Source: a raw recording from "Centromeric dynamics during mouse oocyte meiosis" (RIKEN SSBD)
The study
A collection of confocal time-lapses on SUMO, PIAS ligases, Sgo2 and PP2A at centromeres, and on centromeric cohesion, in mouse oocytes. Some oocytes express a dominant-negative (C350S) form of the SUMO ligase PIAS1 fused to CENP-C, which targets it to kinetochores; others express mNeonGreen-CENP-C without PIAS1(dn), presumably as the comparison.

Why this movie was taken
It is one of several recordings of Sgo2+/+ oocytes expressing mNeonGreen-PIAS1(dn)-CENP-C; nobody chose it for what it shows, so it may be uneventful. Left: maximum projection of 21 planes 1.2 µm apart; green is the fusion, magenta is H2B-mCherry (chromosomes). Right: transmitted light, middle plane only. Field 30 µm, 0.068 µm per pixel; 298 frames about 1.81 min apart, 0 to 536.8 min. The meiotic stage at the first frame is not recorded, and no treatment time is given. Depth is lost in the projection. Jumps of the whole field are probably the microscope re-centring. Images are smoothed, with gamma 0.8 and fixed contrast per channel; bleaching is uncorrected, and 36 missing frames are black.

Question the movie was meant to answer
How do the chromosomes and the green kinetochore signal behave over time in an oocyte with PIAS1(dn) targeted to kinetochores?

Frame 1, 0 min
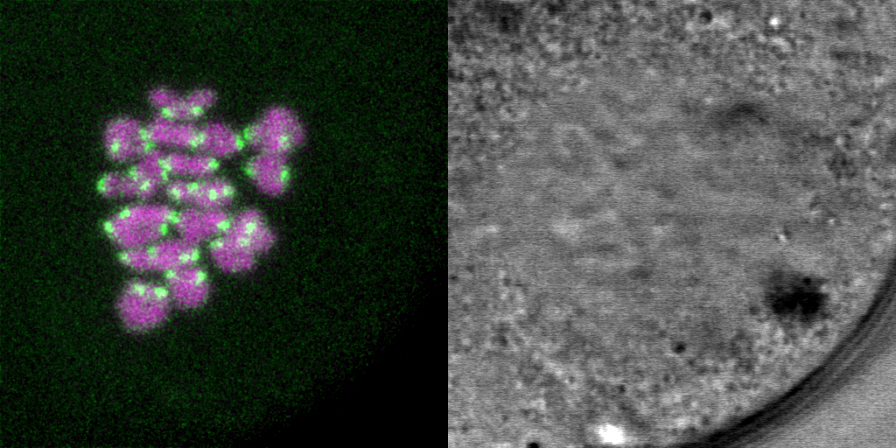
This is a mouse oocyte in meiosis, its chromosomes condensed and free in the cytoplasm with no nuclear envelope visible. In meiosis I, homologues are held as bivalents by crossovers and by cohesin along the arms. Each homologue's two sister kinetochores normally act as one unit, so spindle microtubules pull homologues toward opposite poles. At anaphase I, separase cleaves arm cohesin, while Sgo2 and PP2A protect the centromeric cohesin that keeps sisters together until meiosis II. Tethering catalytically dead PIAS1 to CENP-C should disturb SUMO conjugation locally at kinetochores; whether that affects alignment, cohesion or segregation is the question.

The oocyte is probably in late prometaphase or metaphase I. Many chromosomes are elongated bivalents lying roughly parallel, with fusion protein at both ends, as expected if homologous kinetochores are being pulled apart along a shared spindle axis. Some ends carry two resolvable spots, probably sister kinetochores, still close together. Alignment looks incomplete: several rounder bivalents sit off to the cortex-facing side, although projection may hide their true orientation and merge neighbours. The fusion is concentrated at kinetochores, so targeting works. The chromosomes occupy a smooth, granule-poor area, consistent with a spindle excluding organelles. No homologues have separated into two groups, so anaphase I has not begun.

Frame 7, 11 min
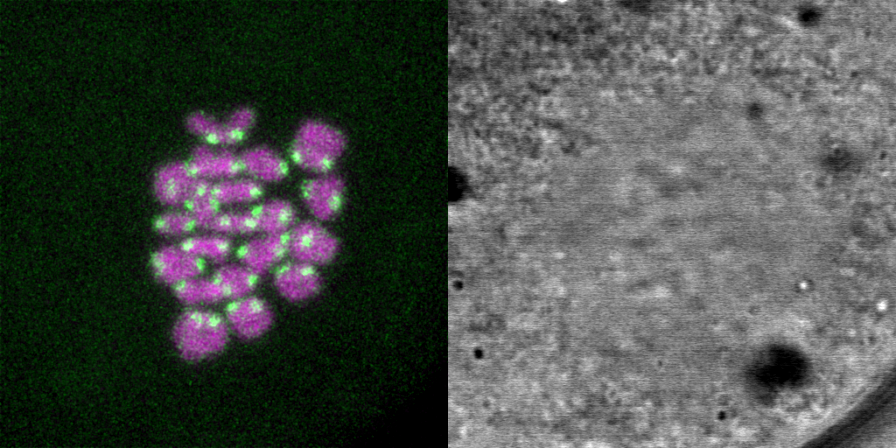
The oocyte is still in meiosis I, with homologues joined and the bivalents shifting only slightly against one another. The one clear rearrangement is on the cortex-facing side, where a lobed mass has resolved into two rounded chromosomes by 9 min. Both carry fusion-protein spots, so these are most likely two bivalents that overlapped and moved apart, rather than homologues separating. About twenty bodies can now be counted, close to the twenty bivalents expected in mouse, which argues against any early loss of arm cohesion.

Most elongated bivalents keep roughly parallel axes with kinetochores at opposite ends, suggesting that microtubules continue to pull on homologues. Yet the bivalents remain several deep along that axis instead of forming one narrow plate. This favours prometaphase over metaphase, although a tilted plate would look similar in projection. The fusion stays concentrated at kinetochores, with no clear change in its distribution, and these minutes alone cannot show whether PIAS1(dn) slows alignment.

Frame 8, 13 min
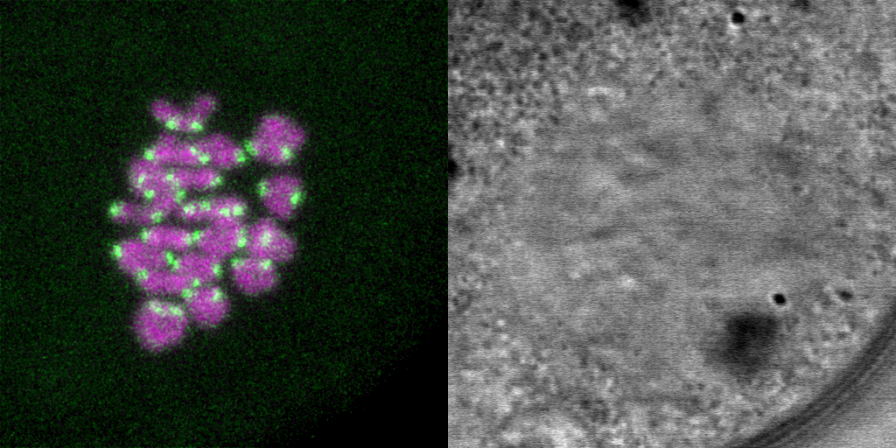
The bivalents are still under bipolar tension and making small local adjustments, with no net progress toward a single plate. Chromosomes, cortex and nearby cytoplasm all shift together, so most of the displacement is re-centring rather than spindle migration.

After allowing for that shift, one rounder bivalent in the middle of the array moves about a micrometre relative to its neighbour, and their four kinetochore signals now lie nearly in a row. The two bivalents probably overlap in projection or lie end to end. The row is not one stretched chromosome, nor a sign of separated homologues. Nearby, kinetochores of two adjacent bivalents have come close together, consistent with microtubule-driven sliding or rotation, though changes in depth could look the same.

The rounded bivalents on the cortex-facing side keep their positions relative to the group, so alignment remains incomplete. PIAS1(dn)-CENP-C stays at kinetochores, and nothing suggests that cohesion has been lost.

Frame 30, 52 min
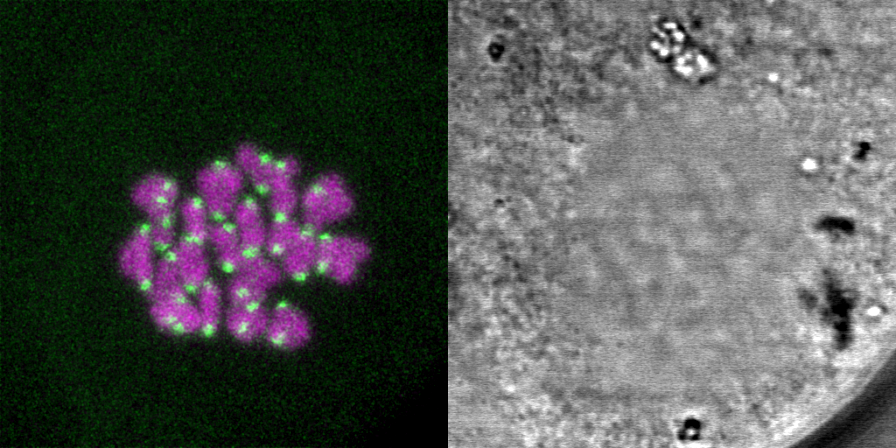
The whole chromosome array turns in three dimensions while its bivalents stay under bipolar tension. By 25–33 min the two kinetochore clusters of many bivalents overlap near the middle of the chromosome, as they would if the spindle axis pointed largely toward the viewer. The bivalents then form a flat rosette, with small ones inside and larger ones around the rim, their kinetochores facing inward and arms outward. By 52 min kinetochore pairs are again well separated, along an axis roughly perpendicular to that at 13 min. Either the spindle reoriented or the oocyte rolled; these views cannot separate the two.

The rosette corrects my earlier reading: much of the apparent misalignment was an obliquely viewed plate, so this is probably late prometaphase or metaphase I, though depth remains hidden. About twenty bodies are countable near 33 min, so homologues are still joined. PIAS1(dn)-CENP-C stays at kinetochores, and its presence has not prevented a plate-like arrangement.

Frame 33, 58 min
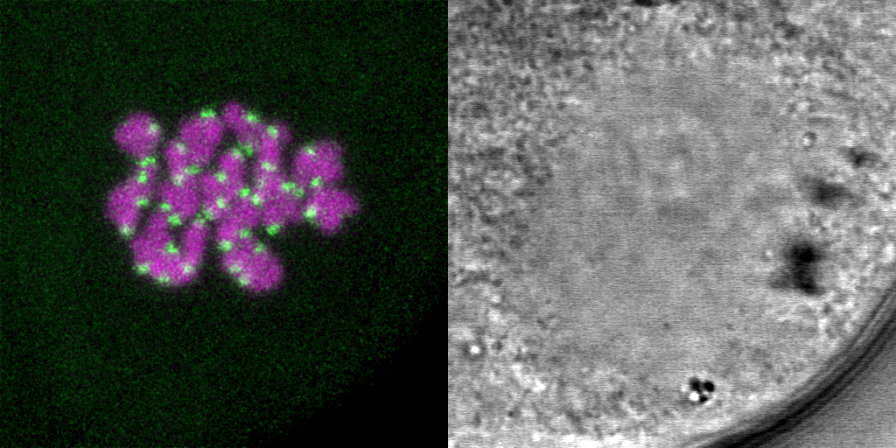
The oocyte stays in meiosis I, its bivalents rocking and sliding within a spindle that still pulls homologues apart without separating them. Near 54 min the central elongated bivalents briefly blur together, then reappear by 56 min, more like a small tilt or wobble of the array than real congression. In the large upper bivalent, the two kinetochore clusters stay about 3–4 µm apart, so tension probably persists while homologues remain linked.

Two changes last longer. A pair of bivalents at the edge facing the cortex, distinct at 52 min, overlap by 56–58 min, through sliding or a change in depth. On the opposite flank, a rounded bivalent stands farther from its smaller neighbour by 58 min; overlap prevents assigning every kinetochore spot between them, so this is not evidence of lost cohesion.

Chromosomes and cortex shift together, giving no sign of spindle migration. PIAS1(dn)-CENP-C remains at kinetochores.

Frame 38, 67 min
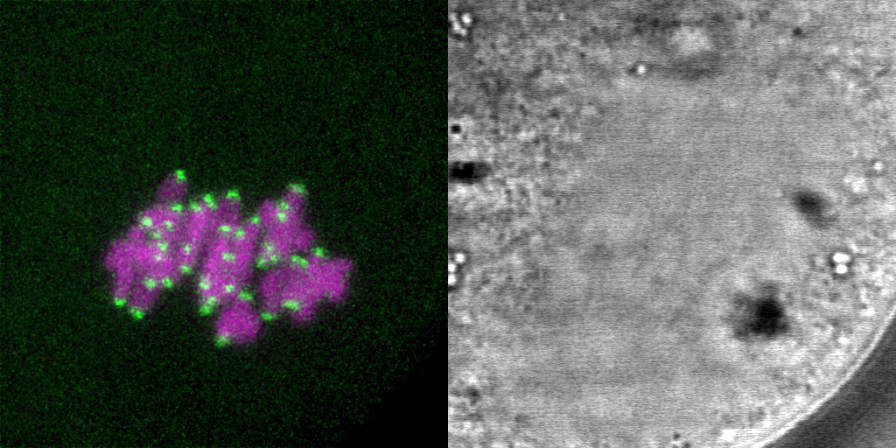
The bivalent array turns further toward a side-on view. The homologues stay joined under bipolar tension. Between 58 and 61 min the broad cluster becomes a band of mostly parallel bivalents, with many PIAS1(dn)-CENP-C spots at its two opposing edges, as expected when sister kinetochores face the poles. So many bivalents changing apparent orientation together within a few minutes fits rotation better than sudden congression. The nearby granules also change completely, so the oocyte may have rolled, although refocusing could do this too.

This view shows alignment more clearly. One bivalent stands off the poleward edge from 60 to 65 min, its kinetochores about 3 µm apart along the shared axis, so it is probably bioriented but off the plate. By 67 min it sits closer to its neighbours, through movement or tilt, while a smaller bivalent projects from the opposite edge. Late prometaphase thus fits better than settled metaphase. An oocyte of the same study expressing CENP-C without PIAS1(dn) also has single bivalents standing off the band before anaphase I, so such outliers need not reflect PIAS1(dn).

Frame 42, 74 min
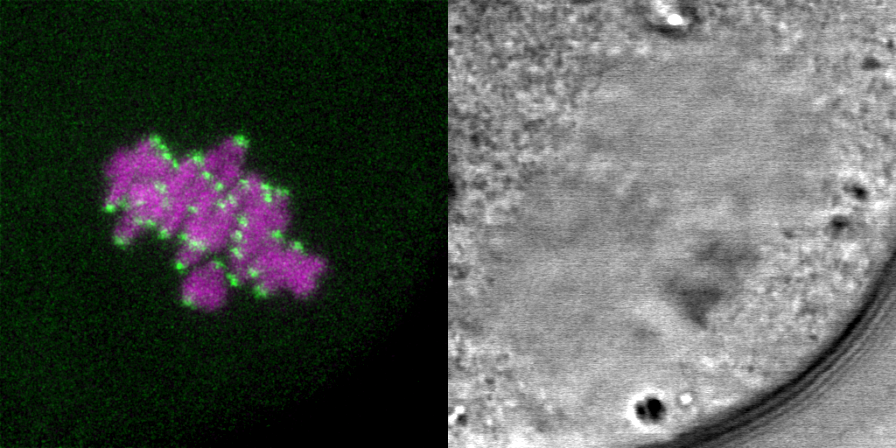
The bivalent array keeps turning while the homologues stay joined under bipolar tension. From 67 to 72 min the band rotates by roughly 20° and its bivalents turn with it, staying mostly parallel. By 74 min their axes and the two kinetochore-lined edges are less distinct, probably because the array tilts toward the viewer. The oocyte's outline and granules also change focus, so whole-cell rolling could contribute alongside spindle rotation.

The bivalent that stood off the edge away from the cortex at 67–69 min lies level with its neighbours by 70–72 min, but a slim bivalent projects from that edge again by 74 min. Congression or tilt could explain the levelling, and in either case it did not last. On the opposite edge, the rounded bivalent looks nearly aligned at 72 min and likewise projects again by 74 min. Its likely kinetochore pair stays about 3 µm apart along the shared axis, so it is probably bioriented but not settled at the plate.

PIAS1(dn)-CENP-C remains at kinetochores, with no sign of anaphase I.

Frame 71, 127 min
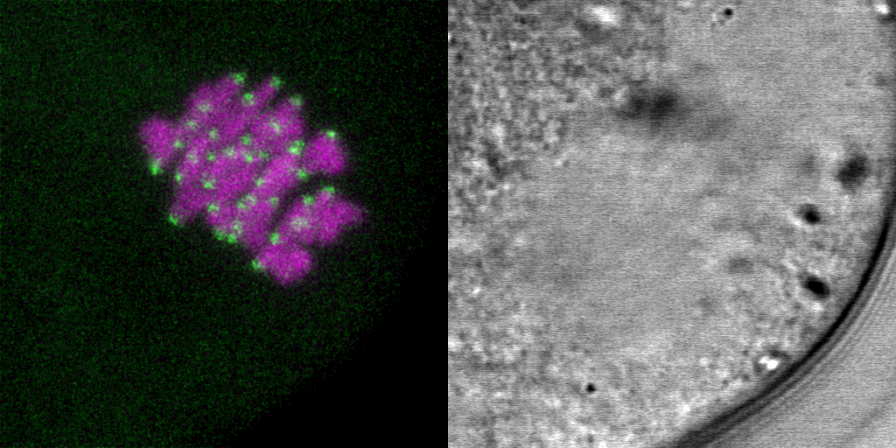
The homologues remain joined, and the bivalents come closest yet to a metaphase I plate before the array turns to an oblique view. At 83 min narrow bivalents still project past the poleward edge that faces away from the rounded outlier. That edge is nearly even at 92 min, but a slim bivalent stands out again at 94 min and settles only by about 99 min, so this looks like oscillation before lasting alignment. PIAS1(dn)-CENP-C then lines both sides of a compact band, with kinetochore rows roughly 4.5–5 µm apart on average, as expected for bioriented bivalents. Because the view stays close to side-on, some of this is probably real congression, and late prometaphase may be giving way to early metaphase I.

From 83 min a smooth, granule-free zone extends from one poleward face of the plate out toward the cortex. It probably marks the unlabelled spindle lying in the plane of view, so one pole may already be close to the cortex.

From 108 to 127 min the array broadens and individual bivalents become resolvable, still mostly parallel. Tilt explains this better than anaphase, because the chromosomes do not split into two groups. Chunky bivalents at the cortex-facing end remain set apart, so the plate may still be imperfect.

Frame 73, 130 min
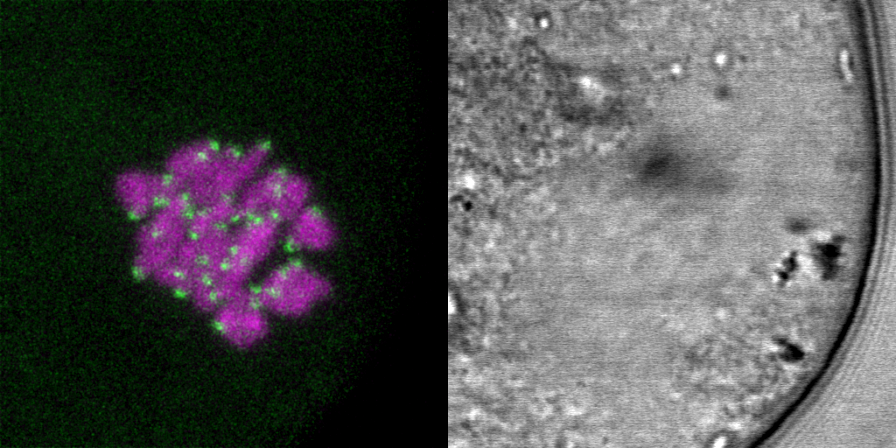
The bivalent array keeps tilting toward an oblique, partly end-on view, while bipolar tension still holds its homologues apart without separating them. At 127 min the bivalents form mostly parallel rows. By 130 min the cluster is rounder, with the outer bivalents beginning to fan out around the rim. The chunky bivalents facing the cortex carry their PIAS1(dn)-CENP-C on the inner side, with the arms bulging outward, and the bivalent on the opposite flank does much the same. This resembles the rosette at 25–33 min, so these bivalents are probably rim members of the plate, which weakens my suggestion at 127 min that they showed imperfect alignment.

The kinetochore clusters of the larger cortex-facing bivalent go from roughly 4 to 3 µm apart, which foreshortening could explain without any loss of tension. Its neighbour overlaps it at 128 min and is distinct again by 130 min, probably through tilt. Chromosomes and cortex shift together, so there is no sign of spindle migration or anaphase I.

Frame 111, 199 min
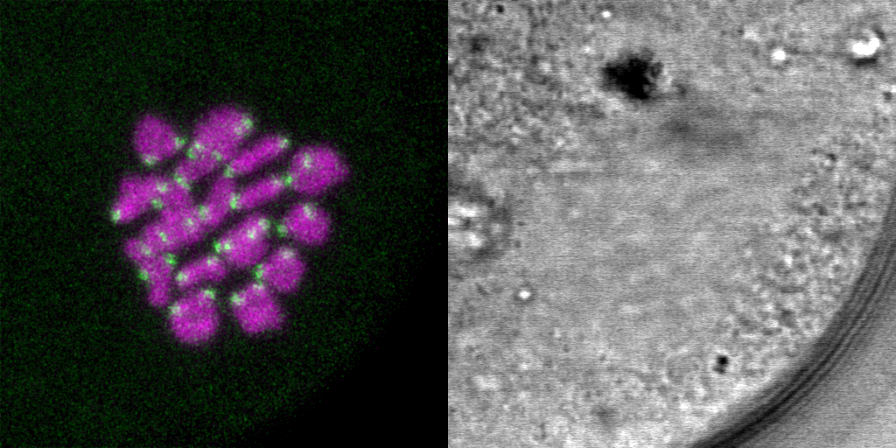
The homologues remain joined under bipolar tension, and the bivalent array rocks between side-on and oblique views before opening toward an end-on one. At 141 min it is a compact band with PIAS1(dn)-CENP-C kinetochores along both long edges, as in a metaphase I plate. The band broadens from 154 min, narrows again around 170 min, and by 199 min most bivalents are individually distinct, slim ones inside and chunky ones around the rim, their kinetochores inward and arms outward. The array is about 15 µm across both as a band and as a rosette, so a tilting disc explains the gaps better than scattering or anaphase. This supports my view that the chunky bivalents are rim members.

The inner bivalents also swing together by roughly 20° between 164 and 188 min. At 199 min their opposing kinetochores lie about 4 µm apart, against roughly 2.5 µm in several rim bivalents, which may be more foreshortened. The granule-free zone still reaches from the plate toward the cortex until about 186 min and is lost from view by 199 min, as expected when the spindle axis swings toward the viewer. The chromosomes themselves make no clear approach to the cortex. Neither chromosome splitting nor loss of cohesion is visible with PIAS1(dn) still at kinetochores.

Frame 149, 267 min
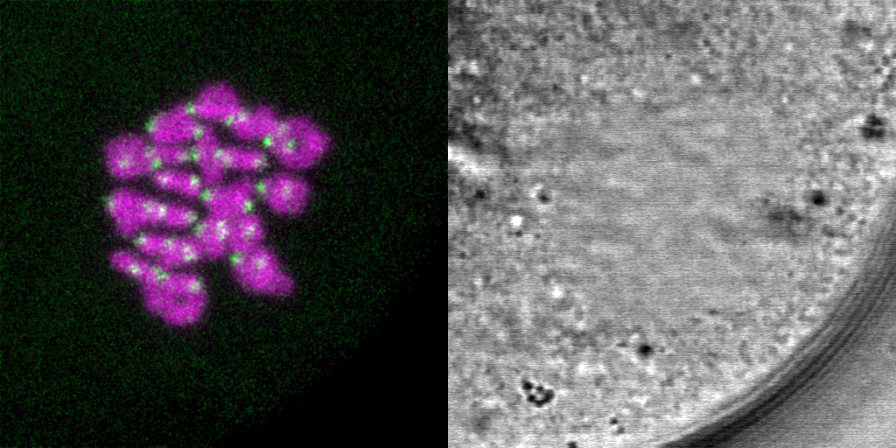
The bivalents stay bioriented in a metaphase-like plate that keeps wobbling, and the homologues have not separated. The kinetochore axes of the slim inner bivalents change little overall until 233 min, then swing together by roughly 40° by 267 min. The chunky rim bivalents largely keep their places around the array, so in-plane rotation of the whole plate is unlikely. The spindle axis probably still points largely toward the viewer, where a modest tilt can change its projected direction greatly. The 20° swing I noted at 199 min may have the same cause. Some inner kinetochore pairs now lie only about 2.5 µm apart, which foreshortening could explain without lost tension.

A cleft opens between two rim bivalents facing the cortex, through sliding or tilt, but each still carries its own kinetochore signals. One of them shows a paler centre at 233 min, probably a ring bivalent with two crossovers. PIAS1(dn)-CENP-C stays at kinetochores. More than four hours without anaphase I is not evidence of arrest, because the starting stage is unknown.

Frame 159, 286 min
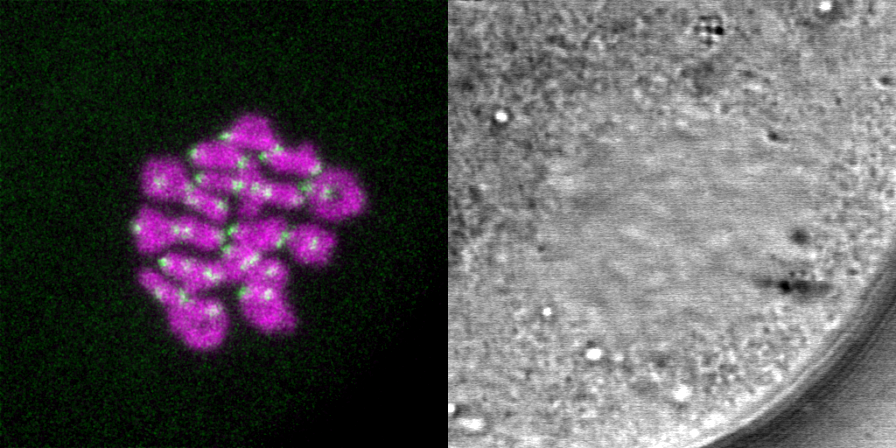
The oocyte holds its bivalents in a metaphase-like plate, with local jostling but no net turning of the array. Slim bivalents still lie inside a rim of chunkier ones, so the spindle axis probably remains tilted toward the viewer, and the wobble I described up to 267 min has slowed.

One small inner bivalent swings by roughly 15–20° between 271 and 277 min and stays turned, while a neighbouring slim bivalent hardly changes direction. This fits a shift in its own microtubule attachments or crowding better than whole-spindle tilt. Gaps beside other inner bivalents open near 277–280 min and close again by 286 min, and the cortex-facing cleft narrows from about 2 to 1 µm, so neither marks separation.

The rim bivalent beside that cleft repeatedly shows a paler centre from 271 to 282 min, strengthening the ring-bivalent reading and implying that arm cohesion and crossovers still hold. PIAS1(dn)-CENP-C stays at kinetochores. Chromosomes and cortex shift together, so neither spindle migration nor anaphase I is evident.

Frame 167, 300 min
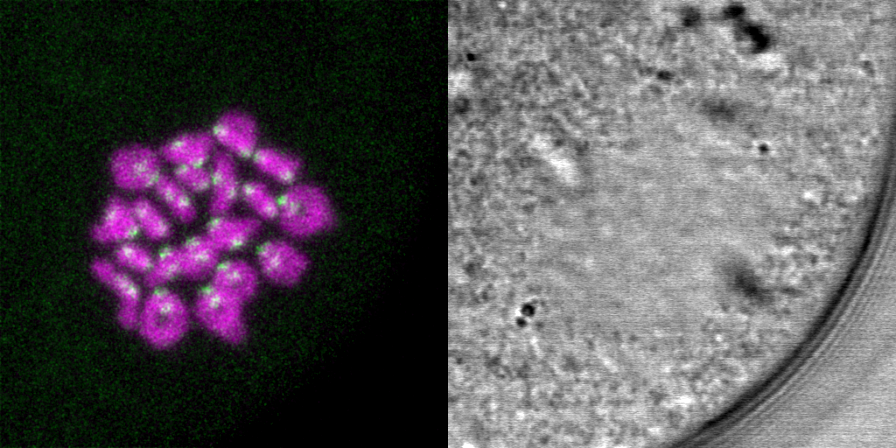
The metaphase-like plate tilts further toward the viewer, with homologues still joined, so the slowing of its wobble at 286 min was only temporary. Between 287 and 295 min, the slim inner bivalents swing together by roughly 30°, and many of their kinetochore pairs shorten in projection from about 3 to 2 µm. The array stays about 16 µm across, so foreshortening explains the shorter pairs better than lost tension. The oocyte's outline and granules also change, so whole-cell rolling may contribute.

By 300 min about twenty bodies are distinct, and most carry a pair of PIAS1(dn)-CENP-C clusters. This argues against premature separation of homologues. A gap opening across the centre lies between intact bivalents and is not anaphase.

One rim bivalent beside the cortex-facing cleft now shows a clear ring, supporting the two-crossover reading. At its side, a slim bivalent resolves as a bent body with kinetochores near the bend and arms splayed outward. The fusion remains at kinetochores.

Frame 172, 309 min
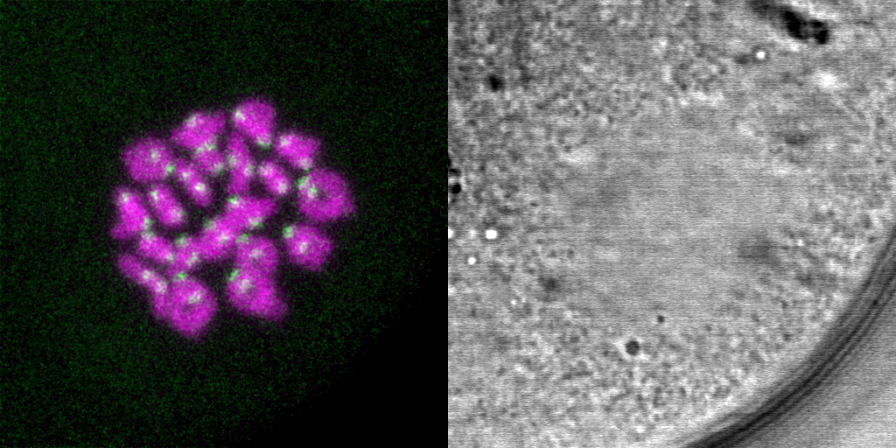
The oocyte holds its plate nearly end-on, with homologues still joined and no net progress toward anaphase I. Individual bivalents keep their places, and the array stays about 16 µm across. The tilt that carried on to 300 min seems to peak near 304 min and then ease slightly: kinetochore pairs of several slim inner bivalents shorten to about 1.5 µm in projection, then lengthen to just over 2 µm by 305–309 min. The ring bivalent's pair changes in the same direction. Such shared changes fit a small rocking of the spindle axis better than separate changes in tension.

Locally, the bent slim bivalent becomes partly hidden beside the ring bivalent from 305 min, and the bivalents along the central gap run together by 309 min. Sliding or tilt would explain both. The ring's pale centre is fainter, probably because of its changed angle rather than loss of a crossover. PIAS1(dn)-CENP-C stays at kinetochores, and nothing shows the spindle approaching the cortex.

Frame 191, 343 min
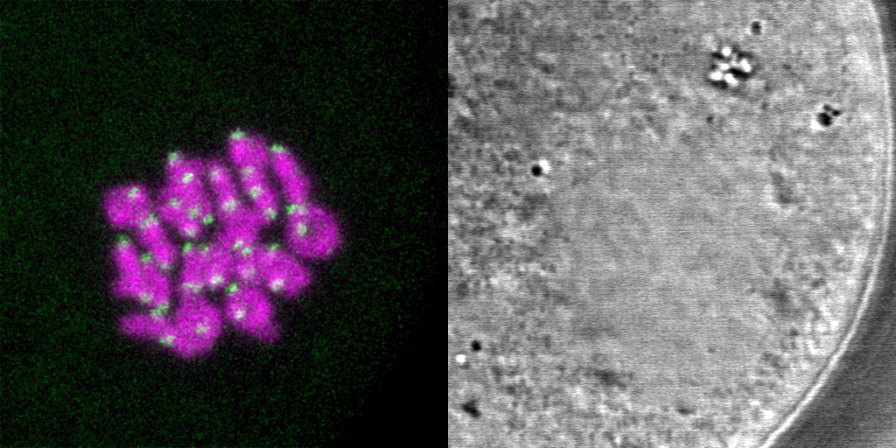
The plate rocks back from its nearly end-on view, with homologues still joined, so the easing at 309 min continues, though not steadily. Kinetochore pairs of several slim inner bivalents lengthen in projection from about 2 to nearly 3 µm by 320 min, shorten again around 333 min, then reach roughly 3–4 µm in some by 343 min. Some of these bivalents also swing by about 25–30° by 333 min and largely back by 338 min. Shared, reversible changes like these fit a wobbling spindle axis or a rolling oocyte better than changing tension.

By 343 min, PIAS1(dn)-CENP-C marks the outer tips of several bivalents on the side away from the cortex, as expected when a tilted plate exposes their poleward ends. The central gap widens at 325–333 min and closes again between intact bivalents, so it is not anaphase. The chromosomes remain one group about 16 µm across, without approaching the cortex.

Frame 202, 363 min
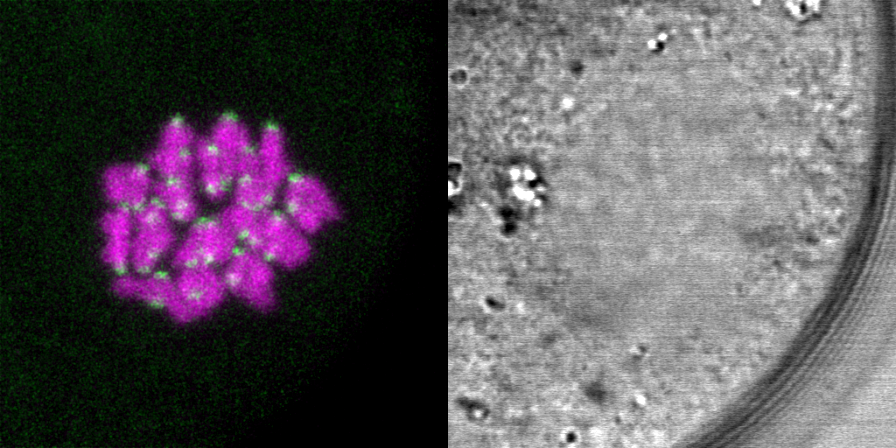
The plate swings toward a side-on view and back while its homologues stay joined, continuing the wobble seen up to 343 min. By 351–354 min the bivalents form a shorter, slanted band, roughly 10 µm deep rather than 13 µm, with PIAS1(dn)-CENP-C at the tips of a row of bivalents along the edge away from the cortex. The array then broadens by 360–363 min as the slim bivalents on both flanks swing together by about 20°. Because the oocyte's outline and granules also change focus between 354 and 360 min, rolling of the whole cell may contribute.

A central gap reopens by 360–363 min, but the bivalents on both sides keep kinetochores at opposing positions, so it is another space within the plate and not anaphase. Kinetochores of the slim flank bivalents remain about 4–5 µm apart in projection, consistent with sustained bipolar tension. The oocyte still shows no anaphase I. Two oocytes expressing CENP-C without PIAS1(dn) began anaphase at about 224 and 240 min of their own recordings, but because starting stages are unmatched this only hints at a delay here.

